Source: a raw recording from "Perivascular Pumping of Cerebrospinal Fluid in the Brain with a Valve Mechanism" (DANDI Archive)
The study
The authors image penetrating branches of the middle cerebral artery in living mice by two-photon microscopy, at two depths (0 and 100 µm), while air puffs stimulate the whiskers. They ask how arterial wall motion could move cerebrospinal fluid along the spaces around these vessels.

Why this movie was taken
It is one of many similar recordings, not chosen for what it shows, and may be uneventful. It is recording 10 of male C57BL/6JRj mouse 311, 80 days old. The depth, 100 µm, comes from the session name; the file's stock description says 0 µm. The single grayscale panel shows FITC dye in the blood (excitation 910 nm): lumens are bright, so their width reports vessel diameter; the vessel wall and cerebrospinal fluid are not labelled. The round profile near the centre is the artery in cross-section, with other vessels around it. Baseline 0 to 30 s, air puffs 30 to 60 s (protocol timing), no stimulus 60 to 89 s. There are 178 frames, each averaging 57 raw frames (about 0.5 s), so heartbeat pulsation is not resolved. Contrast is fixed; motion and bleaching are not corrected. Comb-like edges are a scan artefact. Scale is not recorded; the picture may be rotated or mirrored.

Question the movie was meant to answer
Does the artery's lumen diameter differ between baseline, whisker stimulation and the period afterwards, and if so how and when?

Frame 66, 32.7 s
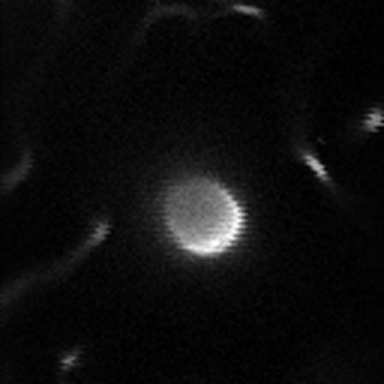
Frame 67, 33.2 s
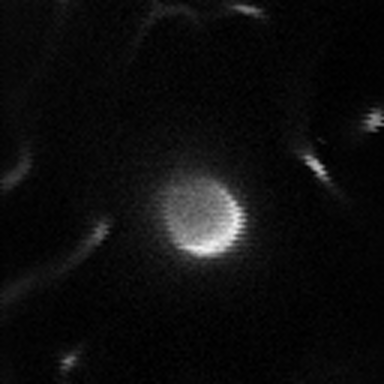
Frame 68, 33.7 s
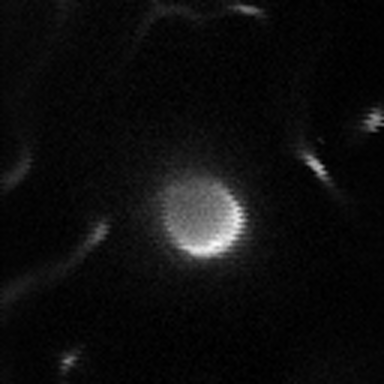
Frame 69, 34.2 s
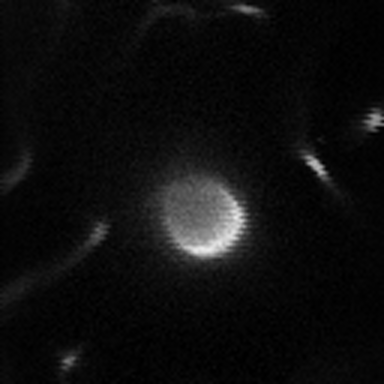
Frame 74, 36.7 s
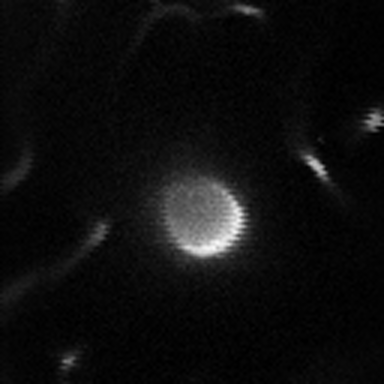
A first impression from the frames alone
The artery nearly recovers in mid-stimulus and then dilates a second time while the puffs continue. Seen: the lumen widens to about 6% above rest at 34.2 s, narrows to 1-2% by about 43.5 s, widens again to about 5% near 46 s and is back to about 1% by 53 s, all inside the scheduled 30 s of puffs. Known from the work cited in the notes: a long whisker stimulus gives a fast peak and then a gradual late dilation that partly needs astrocytes. Here both phases look phasic and the vessel adapts before the stimulus ends. Inference: smooth muscle may receive intermittent drive (renewed whisking, arousal or running), or it may rebound after the first relaxation, with the roughly 11-12 s between peaks close to a 0.1 Hz vasomotor cycle that the stimulus has started. The earlier summary mentions a second rise near 45 s in two other recordings of this mouse, which would make pure chance less likely.

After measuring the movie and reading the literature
Artery widens twice during one whisker stimulus
While a mouse's whiskers were scheduled to be puffed for 30 seconds, a small artery diving into its brain widened by about 6%, mostly recovered, then widened again to about 5% some 12 seconds later; all three recordings opened from this mouse show a second widening at about that moment, smaller in the other two, while the three other mice widen again at other times or not clearly at all.

What cannot be tested comes first: no record of the puff valve, whiskers, running or arousal is available, and the source paper could not be read. The cause is therefore inference.

What is seen: when whiskers are touched, arteries feeding the whisker cortex widen. This artery did so twice within one scheduled 30-second stimulus. It reached about 6% above rest at 34.7 s, fell to 1.9% at 43.3 s, rose to 5% at 46.3 s, and was near 1-2% by 54 s. A matched filter puts the second event at 4.4 against a null spread of 0.8. Blur and uniform brightness controls do not reproduce it, and averaging 57 raw frames of one plane cannot create a several-second rise.

Some measurements are less tidy. The second dilation is lopsided: half-height edges move out in 8 of 8 octants, gradient edges clearly in 5 of 8. The interior dims by about 10%, so half-height may exaggerate one side. Focus similarity drops slightly at that moment. A small artefactual share is possible.

It recurs in 3 of 3 recordings opened from this mouse, with half-rises 44.8, 45.8 and 44.8 s. Alignment is better than circular shifts give (p = 0.007), though this is three trials, one mouse, tested afterwards. The repeats are small (1.7 and 1.5 points) and partial around the circumference. Of the three other mice, one recording each, two widen again at other times (41.2 s; 49.6 and 58.5 s) and one has no clear second peak. No claim about mice in general follows.

Renewed whisking, running, arousal, or an unlogged puff change is the safest account; movement is known to dilate arteries in awake mice. A gap in a common puff train is unlikely, since mouse 312 does not follow it. A slow cycle started by the stimulus is possible: 2 of 3 recordings of this mouse rise a third time before scheduled offset. But the main movie does not, the intervals are unequal and its baseline has no clear 0.1 Hz rhythm. Large unstimulated rises in r5 and mouse 309 favour spontaneous events. The astrocyte late phase fits poorly, because it is gradual.

So the first reader's observation stands, and the interpretation is compatible but unresolved. The nearest paper opened, PMC9780254, already reports two-component responses to 30 s puffs. What remains new is only the brief second peak, at a repeatable time in one mouse. Puff timing, behaviour video and stimuli of several lengths would decide.

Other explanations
1) Slow vasomotor cycle or rebound started by the stimulus (about 20%). For: first-to-second intervals 11.6, 12.1, 10.6 s in 3 of 3 recordings of mouse 311; 2 of 3 (r8, r5) rise a third time, half-rise 58.9 and 59.4 s, before scheduled offset. Against: 1 of 3 (the main movie) has no third rise; next interval is 13.1-14.6 s; no clear resting 0.1 Hz peak in a short 30 s baseline (main 0.046 Hz, 24% of power in 0.06-0.12 Hz; but 42% in r8 and 56% in mouse 312); other mice have other spacings (6.5 s in 312; 8.9, 8.4 s in 305).
2) Coincidental spontaneous dilation (about 15%). For: three trials, hypothesis set afterwards, weak repeats in r8 and r5, unstimulated 3-s rises of 3.5 points in r5 and 7.6 in 309, mostly in the first seconds. Against: alignment p = 0.007, quiet baseline in r10 (0.4) and r8 (0.9).
3) Late astrocyte-dependent phase (about 10%). For: penetrating arteriole, 30 s puffs. Against: published phase is gradual, smooth-muscle calcium falls near 2.5 s and 20-30 s; here a 2-3 s rise, nearly gone by 54 s.
4) Motion, focus or brightness artefact (about 5%). For: small similarity drop, 0.2 px shift, zero movement in three octants on the gradient measure. Against: a check controls. In r5 tissue displacement follows diameter (r = -0.94), including the second bump (-0.54 ± 0.05 to -0.75 ± 0.07 px), which fits real widening but is also shared motion.

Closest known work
Nearest: PMC9780254 (opened, passages): awake mice, 30 s whisker puffs, penetrating arterioles. Same: two-component response to a sustained stimulus. Differs: second component is a gradual, amplified late rise in trial averages; it also says earlier pial work was bimodal with the later phase not amplified. Left as new: a brief second peak, not larger than the first, about 10-12 s later (half-rise), repeated at the same time in 3 of 3 recordings of one mouse.
PMC8802326 (opened, passages): movement and arousal as drivers of dilation; a sufficient cause, not this pattern.
PMC9010417 (opened, passages): locomotion alters whisker-evoked haemodynamics; 2 s stimuli.
PMC12604857 (opened, passages): type-I nNOS neurons support sustained responses and slow oscillation; 5 s stimuli.
PMC11023696 (not opened; abstract): vasomotion locked to a 0.25 Hz visual stimulus.
PMC12567072, PMC10336390 (opened, passages): valve theory, no such diameter trace in the passages read.

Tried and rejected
Fixed-threshold diameter: dimming of the lumen makes a high threshold show false shrinkage. Blur: too small, lowers sharpness. Lateral motion: under 0.5 px in main. Movement-burst proxy: inconclusive; jitter 0.20-0.25 px in r5 at 42-46 s against 0.22 at 14-16 s. Common puff gap: timing differs between mice. Resting 0.1 Hz rhythm: no clear peak in main. Peak-prominence detection in 309 missed an added 3% bump; replaced by a matched filter, whose edge lobes around steep rises were not counted. Tests that cannot be run here: puff-valve and behaviour alignment, stimuli of other lengths, raw 113 Hz frames, a focus stack. Projection, averaging, excerpting: each image is one plane (no projection) averaged over 57 frames; that can blur or halve a fast change but not create a several-second rise; frames are consecutive and none repeats, and only the last 54 raw frames are missing. Searches were limited: two last ones were refused.

